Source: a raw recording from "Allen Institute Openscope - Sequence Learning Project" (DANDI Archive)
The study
Head-fixed mice on a running wheel passively watch three 2 s natural movie clips (A, B, C) while two-photon microscopy images visual cortical areas, before, during and after training on the fixed order A-B-C. It asks whether neurons come to predict a learned sequence, and whether this is common to several areas.

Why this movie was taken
It is one of many recordings, not chosen for what it shows. It is from a training session (repeats 464-474 of 500; one earlier training session), 46 min in. Awake female mouse 703102, 136 days old; primary visual cortex, 263 µm deep. GCaMP6f in upper-layer excitatory neurons brightens when a cell fires. Left: fluorescence. Right: same field as dF/F over each pixel's median in this clip, black 0% to white +54%; decreases are not shown and flickering speckle is noise. 142 frames, about 0.42 s apart, 0 to 59.32 s; each averages 4 raw frames, so fast events are blurred. Pixels 1.18 µm; motion-corrected by the authors, smoothed. Clips run back to back: B is on at 0 s, C starts at 0.7 s, A at 2.7 s, then a change about every 2 s. Running is 0-1 cm/s for the first 6 s, then mostly 5-35 cm/s, with slow spells near 33-36 and 45-48 s.

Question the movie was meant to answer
Which cells brighten, when, and is their activity related to the clips, the repeating order or running?

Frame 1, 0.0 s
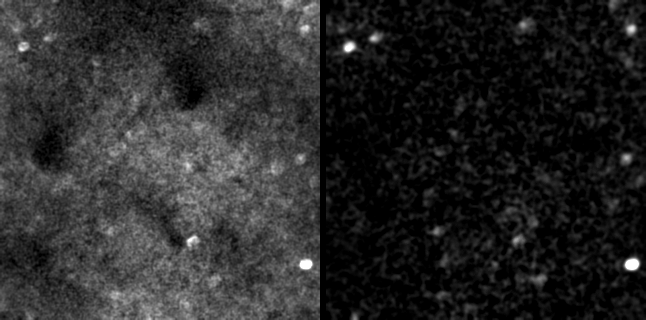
Excitatory pyramidal neurons of upper-layer primary visual cortex are being filmed among dense neuropil, the mesh of dendrites and axons that gives the diffuse glow between somata. The dark patches and the short dark streak are probably blood vessels, or their shadows, since they contain no GCaMP6f. When a neuron fires, calcium enters through voltage-gated channels and binds GCaMP6f; the signal then decays over several hundred milliseconds, so brightness reports recent spiking. Thalamic and local inputs drive these cells according to their receptive fields, while running and arousal can change their gain. After hundreds of A-B-C repeats, the question is whether any cells follow a particular clip, anticipate the next, or track locomotion.

Now, late in clip B with the mouse nearly still, activity is sparse. One neuron near the edge of the field exceeds the top of the dF/F scale, so it has probably just fired a burst. Two neighbours in the opposite corner region and another near a third corner are also elevated, with a few fainter somata, while most tissue stays near baseline. The bright cell beside the dark streak shows only a modest dF/F rise, so much of its brightness is resting fluorescence. One frame cannot tell a response to B from spontaneous firing.

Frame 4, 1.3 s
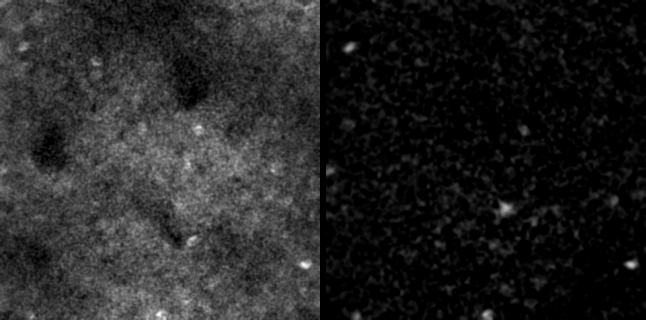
The neurons active late in B are falling quiet as C begins, and a different sparse set is starting to fire. The brightest edge cell drops steadily and is still above baseline at 1.3 s. That slow fall is long for GCaMP6f after a few spikes, so it probably reflects clearance after a strong burst, perhaps with some continued firing. The upper corner neuron stays strong until 0.4 s, then dims, whereas its neighbour is already near baseline by then, so the pair did not share one time course.

About 0.6 s into C, a star-shaped signal appears near the middle of the field, probably a soma with proximal dendrites, and a cell at the lower edge strengthens from 0.8 s. Another lower-edge cell was already raised at 0.4 s, before C, so it cannot simply be responding to C's onset. With the mouse nearly still, locomotion is an unlikely driver, but stimulus tuning, anticipation and spontaneous firing remain open until the clips repeat.

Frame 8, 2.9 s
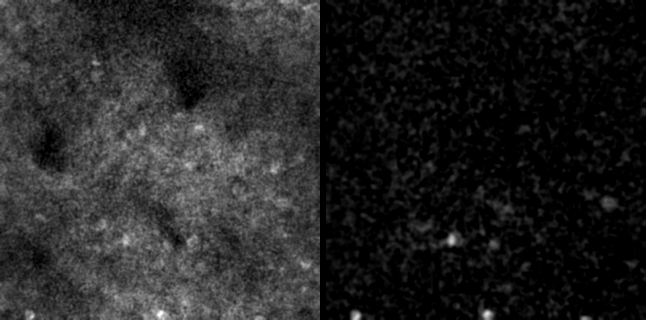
The C-phase activity fades, and a partly different set of neurons lights up as A begins. The star-shaped cell peaks about 1 s into C, then decays by 2.5 s, as expected for GCaMP6f after a short burst. A neuron beside the tip of the dark streak, across it from the bright resting cell, flashes at 1.7 s, is nearly gone by 2.1 s and returns weakly at 2.9 s. The two edge cells from late B finish their decline.

Just after A's onset, a soma across the streak becomes bright and another, nearer the side edge, rises faintly. Both are candidates for A-driven firing, but one onset cannot show tuning.

The two lower-edge cells vanish at 2.1-2.5 s and return together at 2.9 s, having been active in C, so neither looks specific to one clip. The whole dF/F background dims and recovers with them. Tissue detail stays as sharp during the dip, so a focus shift is unlikely; quieter neuropil is more probable, and its recovery 0.2 s after A's onset could be a response to the new clip. With almost no running, locomotion does not readily explain this turnover.

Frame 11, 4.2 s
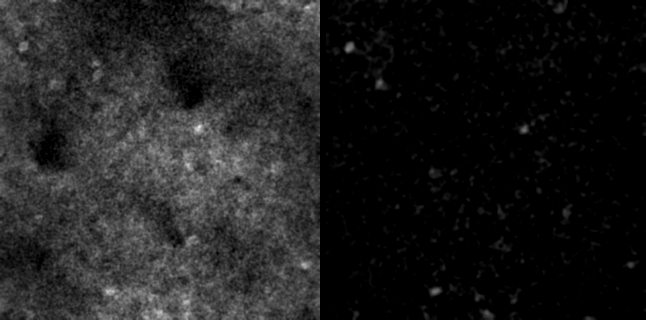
Partway through clip A, one neuron fires a strong, brief burst while the cells active at A's onset fall silent. The soma just below the wedge-shaped dark patch goes from near baseline at 2.9 s to beyond the dF/F scale at 3.4 s, about 0.7 s into A. It fades by 3.8 s and is weak at 4.2 s. This quick decay fits a short burst followed by calcium clearance, without much further firing. It could be responding to a particular feature of A, but only later repeats can test that.

The soma across the streak dims by 3.4 s and is gone by 3.8 s. The lower-edge pair fades more gradually. Because they stay bright at 3.4 s while the neuropil has already dimmed, cells and background are not simply rising and falling together.

By 4.2 s two neurons in an upper corner have brightened, joined by a lower cell first faintly visible at 3.8 s. The mouse is still barely moving, so this turnover is unlikely to reflect running.

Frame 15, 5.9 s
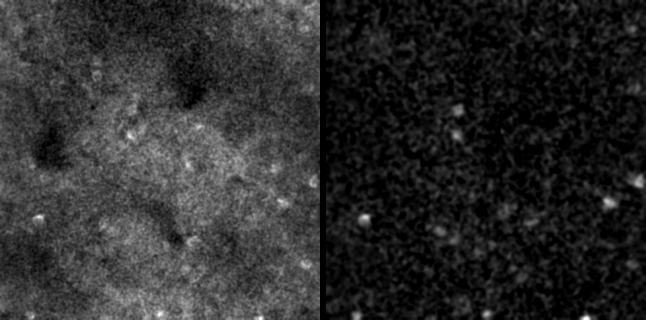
Activity passes to new neurons as A gives way to B, then the whole field's signal rises. The two upper-corner cells go quiet by 4.6 s, when several cells near the lower edge and one on the far side of the streak fire. B starts near 4.7 s, and the frame's 0.4 s averaging may reach past it, so late-A drive, anticipation, a very early B response and spontaneous firing all remain possible. The strongest has dimmed by 5.0 s, suggesting a short burst. A soma beside the streak spans the transition, strengthening at 5.5 s before fading.

About 0.8 s into B, a side-edge neuron exceeds the dF/F scale, then dims; by 5.9 s two neurons below and beside the wedge-shaped dark patch and two near the opposite edge have brightened. These are candidates for drive by different moments of B.

The diffuse rise from 5.5 s precedes running. B-driven neuropil input could explain it, and in other work arousal can precede locomotion. Tissue detail does not change in sharpness, which argues against a focus shift, but the vessel-dark patches brighten as well, so leaked screen light or out-of-focus neuropil may contribute.

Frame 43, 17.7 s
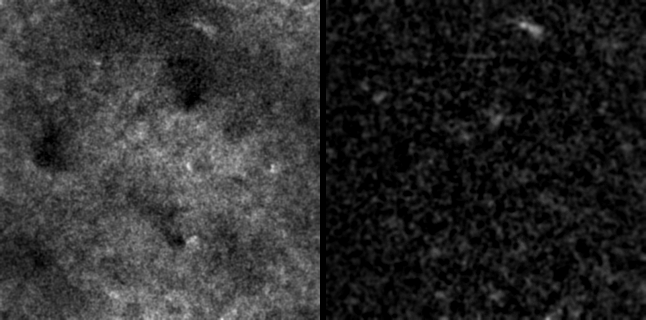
A field-wide rise returns in each B, but the neurons active in B do not reassemble. The haze is raised at 5.9, 11.8 and 17.7 s, about 1 s into B. It is as high in one C, at 7.2-8.0 s, and shows smaller, brief rises just after other C and A onsets. The first B rise came with the mouse still and the next two during the running period, so clip-driven neuropil input now looks likelier than arousal; leaked screen light remains possible. The bright set at 5.9 s is largely replaced at 11.8 s and nearly silent at 17.7 s, apart from an elongated signal near the top edge, where a cell also fired 0.3-0.8 s into A.

A and C offer better candidates. A soma bordering the wedge-shaped patch fires late in C at 8.4 and 14.3 s. A neuron farther out from the patch bursts late in A at 10.1 and 16.4 s, though also in B at 12.2 s, so it is not exclusive to A. At 16.4 s over ten neurons are active together, and most fade within 0.5 s of B's onset, suggesting common drive by late A.

One lower neuron stays active from mid-C through A, peaking around 15.1-16.0 s. Running produces no lasting, field-wide activation here.

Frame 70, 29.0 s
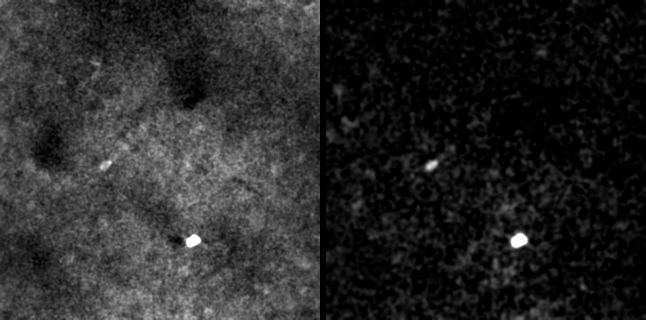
Some neurons return at a fixed time in clip C, while the neuron beside the tip of the dark streak enters a strong burst around B's onset. The soma bordering the wedge-shaped patch fires 1.4-1.7 s into C at 20.2 and 26.5 s, as it did at 8.4 and 14.3 s. Four presentations in a row make a late-C feature the simplest cause, although in a fixed order anticipation of A would look the same. A lower-corner neuron exceeds the scale through C at 18.9-20.6 s and from mid-C at 26.5 s, decaying through A each time, but it was silent in earlier Cs. The neuron farther out from the patch fires again late in A at 22.3 s, but not near 28.2 s.

The streak-tip neuron was active at 20.2 and 26.1 s, both in C, and near baseline at 27.8-28.2 s. It starts to rise at 28.6 s and exceeds the scale at 29.0 s, so anticipation and a B response remain open. A smaller neuron up and across from it is active at 26.1 and 29.0 s too, which suggests shared input, but that cell also fires without it at 27.3 s. Another neuron flashes at the lower edge at 28.6 s.

The haze peaks in B at 18.1 s, with smaller rises after C and A onsets, and is low late in A.

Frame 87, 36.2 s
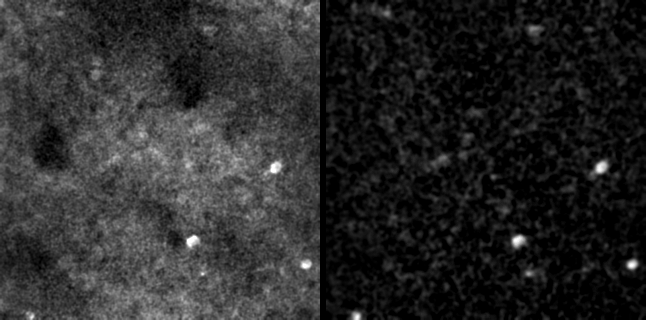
The streak-tip neuron stays in a high-firing episode that runs across clips. From its burst around B's onset it declines to a low level early in C, bursts at 33.2 s, 0.4 s into A, dims at 33.7 s, is at its strongest from 34.1 to 34.9 s across the A-to-B change, and bursts again at 36.2 s. Firing at so many phases makes neither one clip feature nor anticipation a sufficient cause. At 33.2 s its former partner's site and an adjoining soma light up as one elongated signal, so the pairing may recur, but the two signals merge.

Late A recruits edge neurons. One exceeds the scale from 34.1 s and another from 34.5 s, both before B's onset at 34.8 s, and they decay late in B. A third, at the lower edge, flashes at 34.5 s, 0.3 s before B, as it did at 28.6 s, 0.2 s before the previous B. Late-A drive and anticipation of B would look alike here. The soma bordering the wedge-shaped patch fires late in C again at 32.4 s, and mid-C recruits a cluster below the patch that is quiet by A's onset.

The haze is low late in A but rises to its usual B level at 35.3-36.2 s although running is slow, so it follows the clips rather than running speed. Strong somatic bursts at 34.1-34.9 s do not need fast running.

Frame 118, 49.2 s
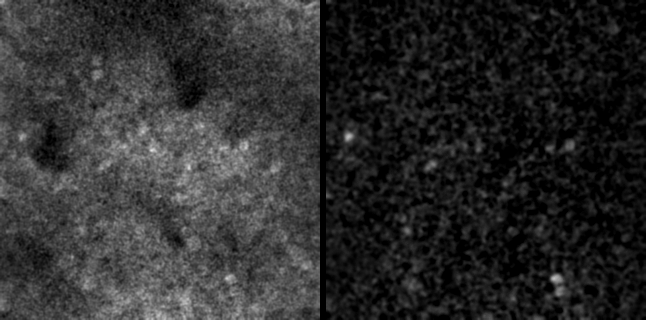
Firing is strong late in clip C, then falls away early in A. At 43.8-44.6 s a central neuron and one near the lower edge stay at or near the top of the dF/F scale, with several weaker cells. Both are only faint by 45.4 s, which fits about a second of firing and then calcium clearance. The soma bordering the wedge-shaped patch fires late in both Cs, at 38.3 and 44.2-44.6 s.

The neuron farther out from the patch bursts late in A at 40.4 s, when the mouse runs fast, but is silent at the matching time near 46.4 s, in the slow spell. Its earlier misses also came at 10 cm/s or less, so running may raise its gain. In other work locomotion increases visually evoked calcium responses of layer 2/3 excitatory V1 neurons [PMC5030095].

The neuropil signal dips at 45.4 s, recovers briefly, and rises again in B from 47.5 s. It was similarly low late in the previous A, at 40.4 s, with fast running, so clip phase explains the dip better than slow running. Nor does slow running silence somata: four neurons at the lower and side edges become strongly active between 45.9 and 46.7 s, and some last to 48.4 s.

The streak-tip neuron fires at 38.3, 41.7-42.1 and 43.3 s, then shows no clear activity around the A-to-B change near 46.8 s, so its episode appears to have ended. Early C recruits different cells at 43.3 and 49.2 s, so clip phase alone does not determine who fires.

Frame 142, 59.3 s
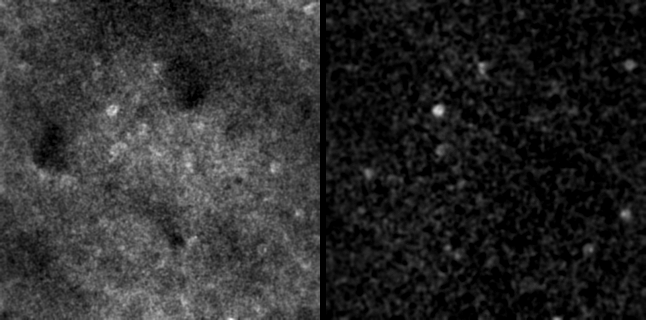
Some neurons keep time with the clips to the end, while firing in B still varies. The soma bordering the wedge-shaped patch fires late in C at 50.5 and 56.4 s, making nine successive Cs since 8.4 s. The neuron farther out from the patch bursts late in A at 52.2 s but not near 58.2 s, although the mouse is running both times, so running alone does not determine its response. The lower-edge neuron that flashed before B at 28.6 and 34.5 s does so again at 52.6 s, but not clearly near 58.5 s.

At 53.4 s, about 0.6 s into B, the population is almost silent. At a nearly matched point in the next B, 59.3 s, one neuron is strongly active and several others moderately so. The strong cell is ring-shaped because its nucleus largely excludes GCaMP6f.

The silence at 53.4 s is brief. At 54.3 s, 1.5 s into B, the outer neuron and a neighbour touching it become very bright together and fade within about a second. They also rose together, more weakly, at 24.0 s in B, so they may share input. A corner cell stays bright from early C into A, suggesting sustained firing. Late C recruits several lower neurons, and one just below the streak bursts 0.3 s before B's onset, too early to be a response to it.

The neuropil is dimmest late in A despite running at 23-35 cm/s, so these dips belong to the clip cycle rather than to slow running.

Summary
Upper-layer pyramidal neurons in primary visual cortex turn visual and local input into brief spike bursts, which GCaMP6f reports over about a second. Small groups took turns firing while most somata stayed near baseline, and partners usually changed from one repeat to the next.

Beneath this turnover, a minority kept time with the clips. The soma bordering the wedge-shaped patch fired 1.4-1.8 s into nine successive Cs, from 8.4 to 56.4 s, missing only the first. The neuron farther out from the patch fired late in five of ten As, and in some Bs.

The streak-tip neuron fired briefly around 8.4, 10.1, 20.2 and 26.1 s, then burst repeatedly from 29 to about 43 s before nearly stopping.

The neuropil rose in the middle of every complete B, rose briefly after C and A onsets, and was lowest late in A.

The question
Activity is related to the clips, for some cells strongly. Of 154 active sites, 20 repeated their timing across cycles at p<0.01, when one or two would do so by chance. Others were not clip-specific: a lower neuron fired near 7.2 s (C), 15.6 s (A) and 48.0 s (B).

Running is neither necessary nor sufficient for strong bursts, and neither the haze nor the number of active cells followed it. It may set gain in single cells: the outer neuron's five late-A responses all came at 8 cm/s or faster, and four of its five misses at 10 cm/s or slower.

A lower-edge neuron fired clearly 0.2-0.3 s before B at 28.6, 34.5 and 52.6 s, and weakly before some others. Late-A drive and prediction cannot be separated when the order never changes. Ten cycles from one session cannot reveal learning.

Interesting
1. The late-C neuron looks stimulus-driven. In this mouse's random-order session 12 days later, the matching soma brightened late in all seven Cs, strongly in six, with the mouse still and whichever clip or grey screen followed. It needs neither the A-B-C order nor running. It was much weaker in a session five days after this one, so its gain or focus may vary. My confidence is high for clip locking, moderate for cell identity. Matching cells across all sessions would test both.

2. Clip phase explains about 60% of the variation in the haze. V1 neuropil responds to visual stimuli more reliably than somata do [PMC5519560], and tissue sharpness did not change, so focus is unlikely. But vessel-dark areas rose nearly as much as neuropil, so leaked screen light or out-of-focus neuropil probably contributes. Recording the clips with the laser off would measure the leak.

3. The streak-tip neuron's episode spans about 15 s and more than two clip cycles. Its excitability or local input may drift independently of the clips. I am confident of the episode, not of its cause. Deconvolved activity across the session, compared with pupil size and running, would show whether such episodes recur and whether neighbours share them.

